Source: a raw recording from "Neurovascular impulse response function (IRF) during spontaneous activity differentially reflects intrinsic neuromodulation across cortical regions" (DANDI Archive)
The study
The authors use widefield imaging of dorsal cortex in awake, head-fixed mice to compare spontaneous neuronal calcium, haemoglobin and release of norepinephrine or acetylcholine, while tracking pupil, whisking and body movement as signs of arousal.

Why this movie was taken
It is one of many resting-state recordings, with no stimulus, and was not chosen for what it shows. The female Thy1-jRGECO1a mouse has windows over both hemispheres and EEG electrodes; anterior is stated to be up, though the picture may be rotated or mirrored. Left: jRGECO1a, population neuronal calcium. Middle: GRAB-NE, norepinephrine. Right: total haemoglobin, i.e. blood volume. All show change from each pixel's clip median (brighter is more); outside exposed cortex is black. Single cells are not resolved. The 54 s excerpt from a 10 Hz recording has 181 frames, 0.3 s apart; in the middle and right panels alternate frames are interpolated. Fluorescence was corrected for haemoglobin absorption, but vessel artefacts can remain; motion and bleaching were not corrected. No spatial scale. Recorded pupil goes from 43% of eye diameter (the recording median) to 27% near 30 s and 32% at the end; whisking and movement are mostly at or below their medians.

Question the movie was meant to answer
How do spontaneous calcium, norepinephrine and blood volume vary over the cortex, and does the relation between neuronal activity and haemodynamics depend on neuromodulation?

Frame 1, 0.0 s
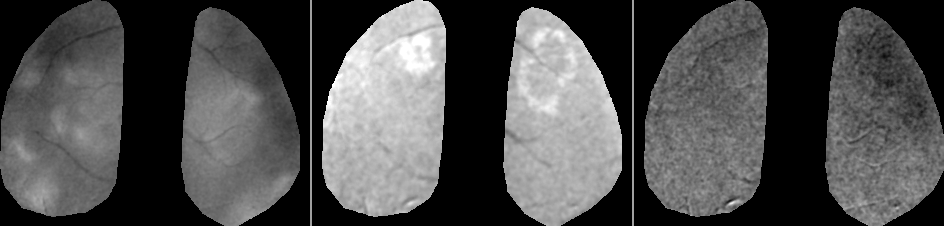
This is the dorsal cortex of an awake, resting mouse, where local circuits, arousal-related axons and blood vessels interact. Thy1-driven jRGECO1a reports pooled calcium in excitatory, mainly pyramidal neurons and their processes. GRAB-NE reports extracellular norepinephrine, which in cortex comes from widely branching locus coeruleus axons. Active neurons normally dilate arterioles and raise blood volume about a second or more later, while norepinephrine can change neuronal excitability and constrict vessels. With no stimulus, the recording asks whether spontaneous activity and blood volume keep a fixed relation as arousal drifts.

The animal starts at its median pupil size, so arousal is intermediate. Norepinephrine is above its clip median over nearly all of both hemispheres, consistent with broadcast release, although uncorrected bleaching would also make the start look high. It is strongest in patchy, ring-like anterior zones, probably frontal or motor cortex. Calcium shows no matching rings, so these may reflect uneven sensor expression, perhaps around injection sites, rather than local release. Calcium is instead modestly raised in separate patches, clearest in the lateral and posterior cortex of one hemisphere, suggesting local rather than global activation. Blood volume has no matching patches and is low anterolaterally in the other hemisphere; one frame cannot establish a lag.

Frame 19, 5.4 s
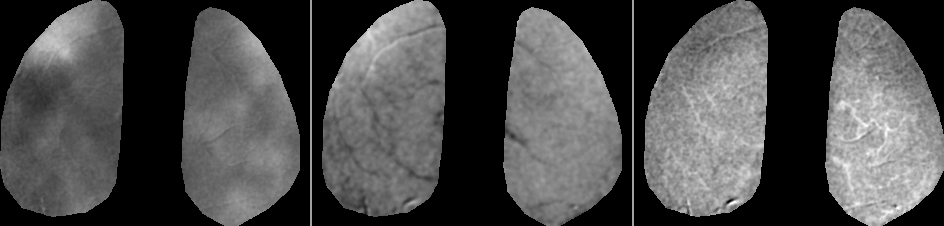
Pyramidal neurons in lateral cortex fire two bilateral flares, and blood volume follows. At 3.0 s the lateral margins of both hemispheres light up together, the strongest activation so far; at 3.9–4.2 s they flare again, before activity moves to frontolateral cortex, mainly on one side, by 5.4 s. Such brief mirrored flares suggest callosal or shared thalamic drive. Blood volume is low from about 1.2 to 4.2 s, most clearly in one hemisphere, then rises on both sides by 5.4 s, roughly 1.2 s after the second flare, as neurovascular coupling predicts. There, branching surface vessels now stand out along their length, suggesting arterial dilation rather than the one-sided edges that motion produces.

GRAB-NE does not make one surge. It dips by 0.6–1.2 s, peaks near 1.8 s, stays high with smaller peaks until 4.2 s, and falls below its starting level by 5.4 s in both hemispheres. Its rebound cannot be bleaching. Locus coeruleus bursts and clearance could produce these swings, but blood volume moves oppositely in the same samples and vessels turn dark in GRAB-NE, so residual haemoglobin absorption probably contributes much. The anterior rings brighten and fade with the surrounding cortex, which supports uneven sensor expression.

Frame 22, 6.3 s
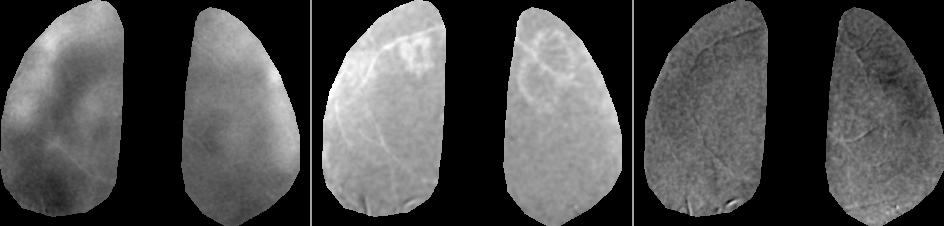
Pyramidal activity now travels backward along the lateral margin of both hemispheres. The frontolateral calcium focus spreads into lateral cortex by 6.0 s, while a matching band on the other side follows nearly the same course. Such mirrored propagation suggests coordination by callosal or shared thalamic input. Medial and posterior cortex is quiet at 5.7–6.0 s, then partly recovers, so this is a redistribution rather than general activation.

GRAB-NE rises again over both hemispheres as blood volume falls and the dilated arterial branches fade, all between one 0.6 s sample and the next. Locus coeruleus output can constrict arterioles, but constriction should trail norepinephrine, so this simultaneous flip fits a shared drive or residual absorption better than cause and effect; the vessels also switch from dark to bright in GRAB-NE. Blood volume is lowest anterolaterally, even beside active lateral cortex, whose dilation may still be pending. Faint dark arcs there, near one norepinephrine ring, make the expression-only explanation of the rings less secure.

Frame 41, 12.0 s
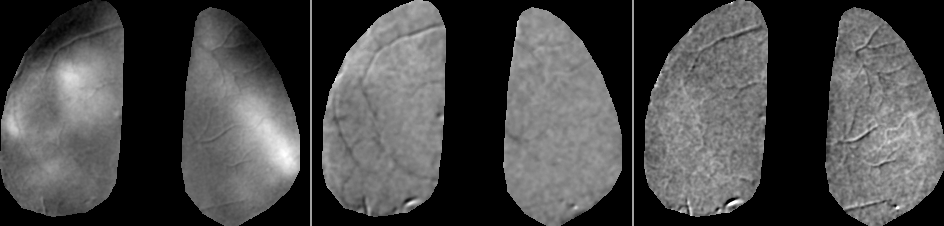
Pyramidal networks fall nearly silent in both hemispheres around 6.9 s, one hemisphere staying quiet to 7.2 s, then restart as local, largely mirrored foci. Frontolateral foci light up near 9.3 s, lateral cortex, perhaps somatosensory, flares on both sides at 10.8–11.1 s, and one hemisphere's lateral cortex flares again at 11.7 s. By 12.0 s activity favours a more medial patch in that hemisphere and an oblique lateral band in the other, while frontolateral cortex quiets in both. Blood volume then rises most around the recently active lateral cortex, as neurovascular dilation predicts.

GRAB-NE makes two broad bilateral swings, high at 7.2 s, lower at 8.4 s, highest at 9.6 s and low by 12.0 s. Repeated locus coeruleus release with clearance between is possible, but nothing here records those neurons, and blood volume swings roughly opposite in the same samples, so residual absorption may supply part of each swing. It is not the whole signal, because GRAB-NE rises again between 10.2 and 10.8 s while blood volume also recovers. The rings appear at the highs, again consistent with sensor expression. Paired bright and dark vessel edges at 9.0 and 12.0 s indicate motion, weakening my earlier vessel-based evidence for dilation.

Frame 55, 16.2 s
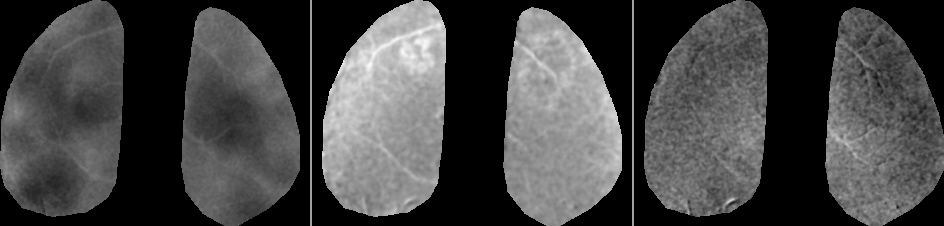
Arterial branches over the lateral cortex of one hemisphere probably dilate about 0.5–1.5 s after that area's activity, as expected from neurovascular coupling. That hemisphere's frontolateral-to-lateral calcium flares intensely at 12.3 s, and smaller lateral foci appear on both sides at 12.6 s. Its blood volume rises along the lateral branches, then extends to more anterior ones by 13.2 s before fading. These branches brighten along their length without paired edges, restoring some of the dilation evidence I had discounted. They are matched by dark branches in the GRAB-NE signal, so residual haemoglobin absorption contaminates it there.

Pyramidal activity meanwhile cycles between off and on over both hemispheres: it drops broadly at 13.5 s, returns as a strong bilateral lateral-to-medial flare at 13.8 s, is quiet again at 14.4 s and broad at 14.7 s. Blood volume peaks at 15.0–15.6 s, strongest in one hemisphere, a delay after these flares that dilation would explain, although motion edges sharpen the vessels.

At 16.2 s GRAB-NE jumps bilaterally as blood volume falls, within one 0.6 s sample, and calcium weakens. A locus coeruleus burst is possible, but so simultaneous a reversal fits absorption or a shared drive at least as well. The anterior ring, dark at 13.2 s and now bright, may follow sensor gain.

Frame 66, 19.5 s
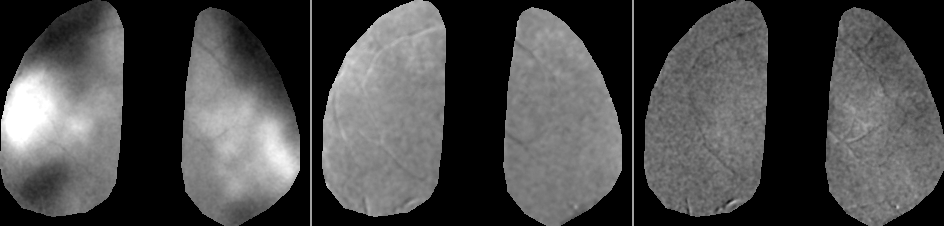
Pyramidal activity shifts from quiet to strong local fluctuations. Calcium is low at 16.8 s; foci appear mainly in one hemisphere at 18.0 s, collapse by 18.3 s, restart laterally at 18.6 s, spread to both sides at 18.9 s and become an intense lateral flare by 19.5 s. The flare, probably somatosensory, is bilateral but larger in one hemisphere, and frontolateral cortex goes quiet on both sides. This on-off pattern resembles the synchronised activity of drowsiness, though lateral cortex also flared strongly earlier in the recording, when the pupil was larger.

GRAB-NE peaks bilaterally near 16.8 s, falls part-way by 17.4 s, and then holds a plateau above its median until 19.2 s. The calcium flare is already growing on that plateau, so a fall in norepinephrine is not needed to start it; the clear drop begins only as the flare peaks.

Blood volume is lowest around 16.8 s and largely recovers by 18.0–18.6 s. The large flare comes later, so it cannot explain this recovery; waning noradrenergic constriction may, though residual absorption remains possible. No matching lateral rise in blood volume has appeared yet, as expected if dilation lags.

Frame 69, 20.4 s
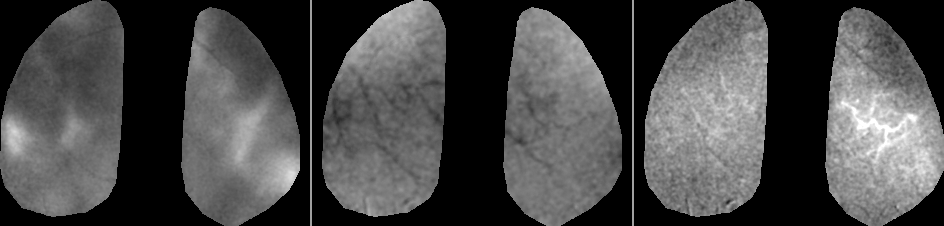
Arterioles now dilate as the lateral flares burn out, the delayed vascular response I was waiting for. In one hemisphere an arterial segment brightens at 19.8 s, and by 20.4 s its whole tree stands out without paired edges. Blood volume in the surrounding tissue rises on both sides, while anterior cortex stays low. This follows the activity of 18.9–20.1 s by roughly a second. The hemisphere with the stronger vessel response lies opposite the brightest focus of 19.5 s, but its own flare is broad and, summed over 19.5–20.1 s, about as large, so unequal dilation here may reflect arterial layout or vascular reactivity rather than a failure to follow calcium.

Pyramidal activity pulses: the brightest flare weakens at 19.8 s as the opposite lateral cortex peaks, both hemispheres are strongly active at 20.1 s, and activity collapses by 20.4 s to small lateral and medial foci, while posterior cortex recovers. This suggests alternating active and silent states, possibly delta-like, though 0.3 s sampling cannot establish the rhythm.

GRAB-NE appears to fall further mid-cortex, but dark vessels there suggest that residual haemoglobin absorption contributes to the dip.

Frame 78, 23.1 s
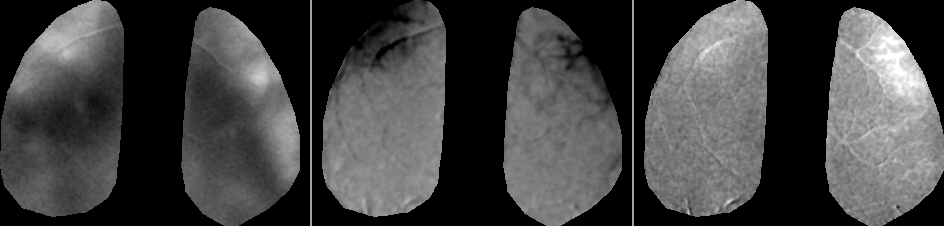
Pyramidal activity moves forward into frontal cortex, and blood volume follows it, most strongly in one hemisphere. Calcium foci reappear in lateral and frontal cortex on both sides at 21.0 s. The lateral foci fade, while the frontal ones peak bilaterally at 21.6–22.2 s and persist more weakly. Behind them, lateral cortex falls silent on both sides at 22.2 s; by 23.1 s the quiet reaches medially, perhaps a local down state.

Blood volume around the dilated arterial tree peaks near 21.0 s and fades. Anterolateral blood volume there, low until 21.6 s, is rising by 22.2 s and strong at 22.8–23.1 s, roughly a second after the frontal flare, as neurovascular coupling predicts. The other hemisphere's similar flare brings about half that rise, so the vascular gain again differs between the sides.

GRAB-NE recovers mid-cortex as blood volume falls there, but darkens frontally along vessels on both sides. Such a local reversal, following frontal activity just as blood volume does, argues against broadcast release and for residual absorption, though its strength where blood volume rises less suggests sensor gain or oxygenation also contributes. Paired vessel edges indicate motion.

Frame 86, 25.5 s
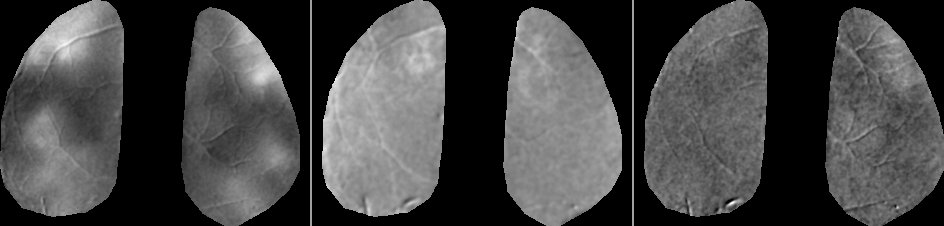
Pyramidal activity keeps hopping between cortical areas. The silent band refills by 23.4 s, posterior foci follow, and frontolateral foci at 24.6 s are joined by lateral flares on both sides by 24.9–25.2 s. These strong local fluctuations continue both while GRAB-NE is low and while it rises, so they do not depend on one norepinephrine level.

Blood volume stays high anterolaterally in one hemisphere until about 24.6 s, when the frontal drive of 21.6–22.2 s has worn off, and drops on both sides by 25.2 s.

GRAB-NE darkens across both hemispheres at 24.0–24.6 s, then rises bilaterally by 25.2 s, too fast for bleaching. The earlier frontal dip thus joins a broad fall, deepest along vessels over the cortex with high blood volume. A locus coeruleus burst followed by constriction could end the trough, but blood volume and GRAB-NE reverse in the same 0.6 s sample, and constriction would be expected to trail. Residual absorption or a shared drive therefore accounts for the reversal at least as well. The anterior ring zone swings from dark to bright with the rest, which fits sensor gain but does not separate these possibilities. Vessel edges then indicate motion, so the animal may have shifted.

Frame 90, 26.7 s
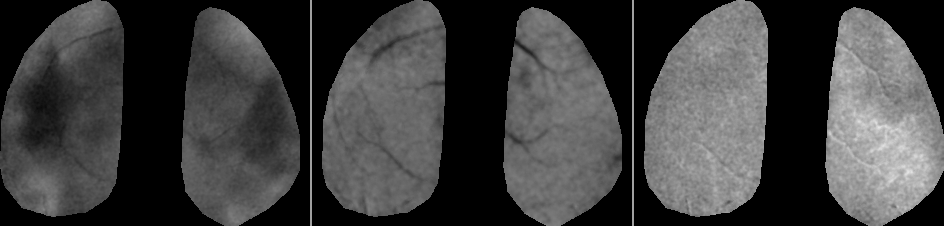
Pyramidal networks across both hemispheres fall nearly silent at 25.8 s, then rebound broadly by 26.1 s. The frontolateral foci collapse into the deepest silence and stay quiet during the rebound, while lateral and posterior cortex flares on both sides, most intensely in one hemisphere. By 26.7 s the lateral cortex is silent again and frontal activity is partly recovering. This extends the local down states I proposed to a near-global one, probably a slow-wave-like off-on cycle set up by thalamocortical and callosal coupling, and fitting the narrowing pupil.

Norepinephrine peaks around this silence and wanes during the rebound, though the dark vessels at 26.4 s indicate that residual absorption contributes to the fall.

Blood volume turns upward by 26.1 s and is strongest at 26.7 s in lateral-posterior cortex, near the larger flare. Only 0.6 s has passed, so earlier lateral activity and waning constriction probably contribute. The other hemisphere rises more evenly, despite its own flare.

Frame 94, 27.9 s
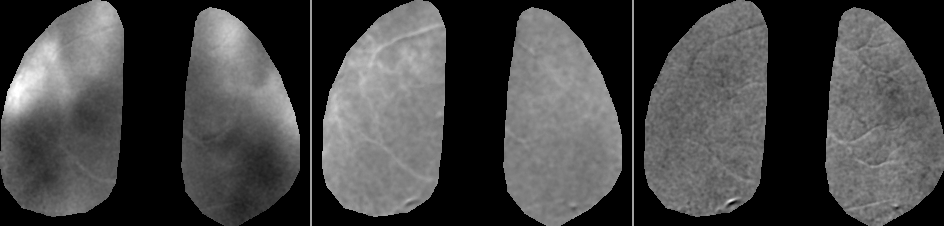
Arterioles probably complete the delayed response in the hemisphere that had the larger lateral-posterior flare. Blood volume there peaks at 27.0 s, with fine branches bright along their length, about 0.9 s after the 26.1 s rebound. This timing fits neurovascular coupling better than the early upturn did. A smaller rise covers the other hemisphere, and both fall by 27.6–27.9 s; a rise and fall each taking about 0.6 s is brisk for arterioles, so part of it may not be calibre.

GRAB-NE is low at 27.0 s and rises bilaterally afterwards, as the mirror image of blood volume in the same samples. Fresh norepinephrine release could add constriction, but the shared timing, and an anterior vessel that turns bright in GRAB-NE as it darkens in blood volume, point to residual absorption as a large contributor. Paired vessel edges at 27.9 s also indicate motion.

Pyramidal activity pulses: frontolateral foci appear on both sides at 27.0 s, collapse at 27.3 s and return at 27.6 s, reaching back into lateral cortex by 27.9 s while posterolateral cortex stays quiet. This supports delta-like cycling, although sampling is too slow to fix its rate. Anterolateral blood volume has not yet responded.

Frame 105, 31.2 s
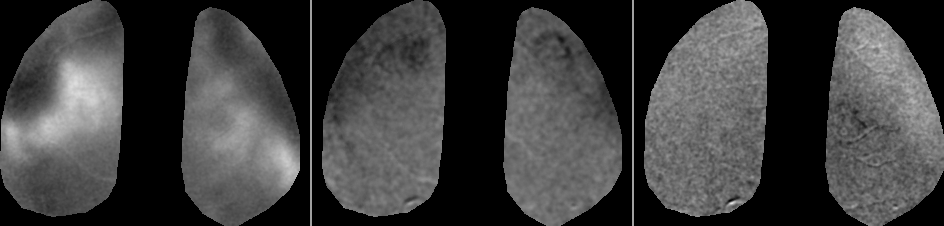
Pyramidal activity pulses repeatedly between frontolateral and lateral cortex over both hemispheres, probably as slow waves carried by corticocortical and thalamocortical coupling. The frontolateral flare gives way to mirrored lateral flares at 28.5 s, posterior cortex is most active at 28.8 s, and lateral cortex flares again at 29.1 s, over silent frontolateral cortex, before collapsing to small foci by 29.7–30.0 s. Frontal-to-middle cortex lights up broadly at 30.3 s, frontal cortex alone leads at 30.6 s over a quiet middle, and by 31.2 s activity fills that middle while its origin goes silent. Backward shifts therefore occur, but with re-flares between them, so these are not two clean travelling waves. They occur as the pupil reaches its smallest, as expected in drowsiness.

GRAB-NE peaks near 28.2 s and falls bilaterally by 30.0 s; the first lateral flare therefore begins while it is high. Blood volume is lowest at 28.2–28.8 s, and the anticipated anterolateral response does not appear by 29.1 s. The broad rise at 30.0 s comes about a second after the lateral flares, as delayed dilation predicts; waning constriction may add, though vessels flipping from bright to dark in GRAB-NE again indicate residual absorption.

By 31.2 s anterior blood volume rises mainly opposite the stronger frontal flare, while the GRAB-NE rings darken on both sides.

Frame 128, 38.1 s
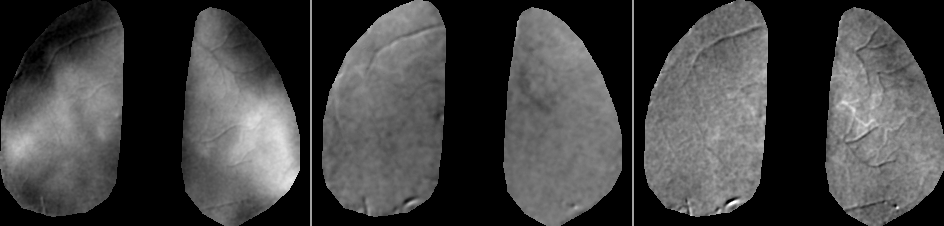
Pyramidal populations run at least two more frontolateral-to-lateral cycles about 2 s apart, again probably slow waves. Frontolateral cortex flares at 31.5 s; by 32.1–32.4 s nearly all cortex is quiet except compact, mirrored frontolateral foci, their symmetry fitting callosal or shared thalamic drive. Lateral cortex then flares intensely on both sides at 33.3 s. After another broad silence at 34.2 s, frontolateral cortex flares bilaterally at 34.5 s, lateral and mid-cortical patches follow at 34.8 s, and at 35.7 s only the lateral margins stay strongly active, amid deep silence. Medial cortex refills by 36.9 s while lateral cortex quiets, before lateral-posterior cortex flares at 38.1 s.

GRAB-NE is highest near 33.6 s and lowest at 34.8 s, with blood volume moving the opposite way. Delayed dilation after the 33.3 s flare, weaker constriction and residual absorption, marked by dark GRAB-NE vessels, all fit. Yet blood volume is lowest at 36.0–36.6 s, when GRAB-NE is below its 33.6 s level, so the two are not exact mirrors; the calcium silence of 34.2–35.7 s may contribute.

At 38.1 s a medial arterial segment brightens in one hemisphere, about 1.2 s after nearby activity, suggesting local dilation. The frontal vessel edge shared by all three signals instead indicates motion.

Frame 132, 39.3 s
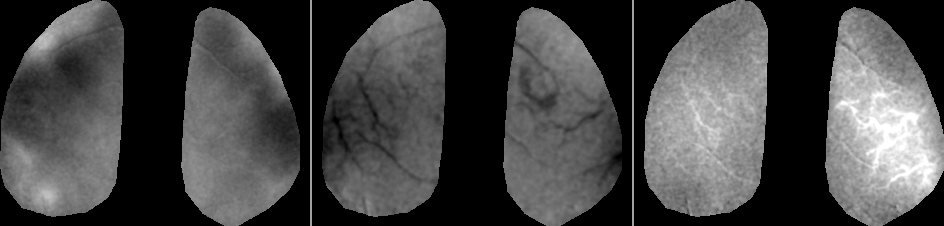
Arterioles in one hemisphere mount a delayed response about as strong as the one at 21.0 s. The medial segment noted at 38.1 s is joined by lateral branches at 38.7 s, and by 39.3 s most of the tree and surrounding tissue have high blood volume. This comes about 1.2 s after that side's lateral-posterior calcium flare and stops near the border with anterior cortex that had been quiet, as local neurovascular coupling predicts. Motion edges fade by 39.3 s while the tree persists, supporting dilation. The other hemisphere's lateral flares at 38.4–38.7 s have so far brought only a modest rise.

Pyramidal activity meanwhile breaks into smaller foci at 39.0 s; by 39.3 s lateral cortex is quiet on both sides and the frontal margin lights up, probably starting another slow cycle.

GRAB-NE falls mid-cortex. Its vessels darken most where blood volume rises little, so absorption does not simply track blood volume; oxygenation may contribute. The anterior ring darkens only in the hemisphere with the vascular response, while the opposite ring scarcely changes. A broadcast norepinephrine decline should dim both, so this one-sided dimming probably reflects local haemodynamics rather than release.

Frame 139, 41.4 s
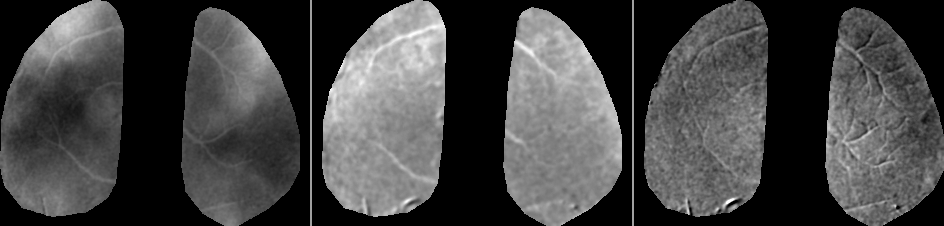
Pyramidal activity broadens medially at 39.6–40.2 s, then flares frontolaterally on both sides at 40.8–41.1 s as lateral cortex quiets. By 41.4 s it has moved inward and backward in one hemisphere, probably another slow wave; any vascular response may still be pending.

Blood volume peaks near 39.9–40.2 s and spreads beyond the dilated tree into both hemispheres, including anterior cortex, as expected after the lateral flares of 38.4–39.0 s. It stays high at 40.8 s, then collapses by 41.4 s, the fastest bilateral fall so far. Paired vessel edges by 41.1 s indicate motion, so vessel calibre cannot be judged.

GRAB-NE reaches its deepest trough at 40.2 s in both hemispheres and climbs to a bilateral high by 41.4 s, most of the climb falling in the same 0.6 s sample as the blood-volume collapse. A locus coeruleus burst with renewed constriction could do this, and whisking is slightly above its quiet level around now, but constriction should trail release. Residual absorption, motion or a shared drive remain at least as likely. The trough is deeper in the hemisphere with the smaller blood-volume rise, so absorption does not scale simply with volume; sensor gain or oxygenation may differ between the sides.

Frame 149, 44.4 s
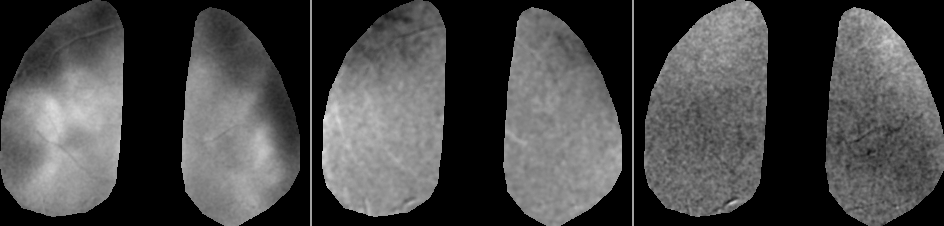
Pyramidal networks complete another off-on cycle, probably a slow wave. Lateral foci flare on both sides at 42.0 s, then nearly all cortex falls silent at 42.3 s, most deeply in one hemisphere's anterolateral cortex. Low blood volume should brighten undercorrected calcium, so this silence is unlikely to be absorption. Activity restarts frontally by 42.9 s, sharpens into mirrored frontolateral foci at 43.8 s, then fills middle and posterior cortex by 44.4 s as frontal cortex goes quiet. Posterior recovery begins before the frontal foci fade, so this is not one simple travelling front.

Norepinephrine peaks near 42.0 s, just before the silence, as around 25.8 s, then wanes as blood volume recovers. Blood volume next rises anteriorly, most clearly anterolaterally in one hemisphere, while middle and posterior cortex stays low. This fits delayed dilation after frontal activity, with the posterior response still pending. GRAB-NE darkens mainly in that anterior zone, especially on the side with the weaker rise, so residual absorption alone does not explain the pattern.

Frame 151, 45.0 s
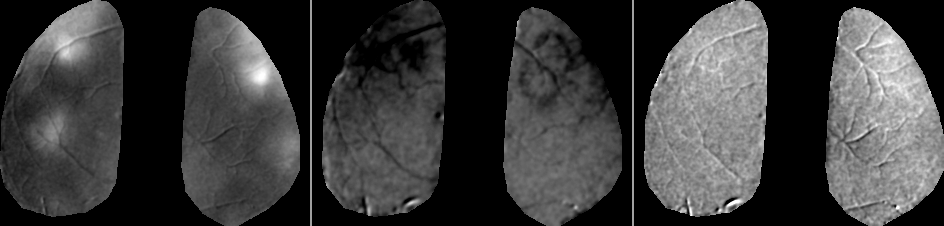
Pyramidal networks run another fast off-on cycle, now led by the frontolateral cortex. The mid-cortical and posterior activity of 44.4 s fades by 44.7 s, leaving frontolateral cortex most silent on both sides. Within 0.3 s that same region flares as compact, roughly mirrored foci, with smaller lateral foci behind them and quiet tissue between. This looks like rebound from a down state at several sites rather than one travelling front. Only 0.9 s separates it from the last frontolateral flare at 44.1 s, shorter than the roughly 2 s cycles of 32–36 s, so the rhythm is irregular.

Blood volume rises over both hemispheres by 45.0 s, including the middle and posterior cortex whose response I thought pending. It comes about 0.6 s after the 44.4 s activity and 0.9 s after the frontolateral flare, so both probably contribute. Paired vessel edges in all three signals indicate motion, so dilation cannot be judged.

GRAB-NE falls bilaterally in the same sample, its fastest drop of the recording. Clearance of norepinephrine alone is unlikely to be this abrupt and so exactly timed to the blood-volume rise; the dark vessels indicate that absorption contributes. Its anterior zone darkens most on the side with less blood-volume rise, so sensor gain or oxygenation also matters.

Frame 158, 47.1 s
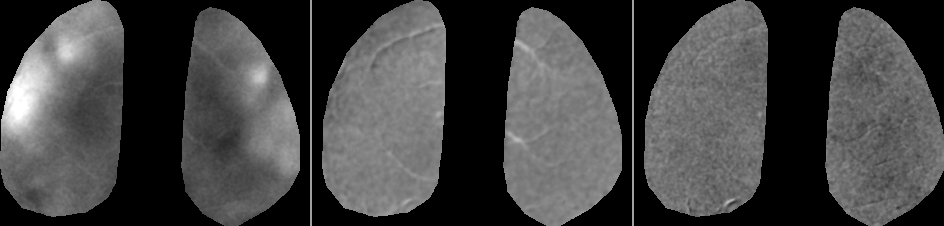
Pyramidal networks in lateral cortex fire two bilateral flares 1.5 s apart, probably active states of a slow-wave-like rhythm. The frontolateral foci shut off by 45.3 s as weak lateral foci appear. By 45.6 s these become among the most intense flares so far, nearly mirrored, with activity reaching medially in one hemisphere. They have already collapsed by 45.9 s, and activity is weak and even at 46.2 s. Small frontolateral foci then return before lateral cortex flares again at 47.1 s, more strongly in one hemisphere, over a quiet middle.

GRAB-NE climbs from its trough at 45.0–45.6 s to about its median at 47.1 s, so the first flare comes in the trough and the second when the signal is intermediate; neither level is required for flaring.

Blood volume falls over both hemispheres as GRAB-NE rises, and lateral cortex shows no absolute rise 1.5 s after its intense flare, unlike at 39.3 s. It does fall about 0.3 µM less than the rest of its hemisphere, so local dilation may be hidden beneath the widespread fall, although anterior blood volume fading from its own peak contributes to that difference. Noradrenergic constriction could supply the widespread component, but the vessels flip from dark to bright in GRAB-NE, so residual absorption exaggerates the opposition.

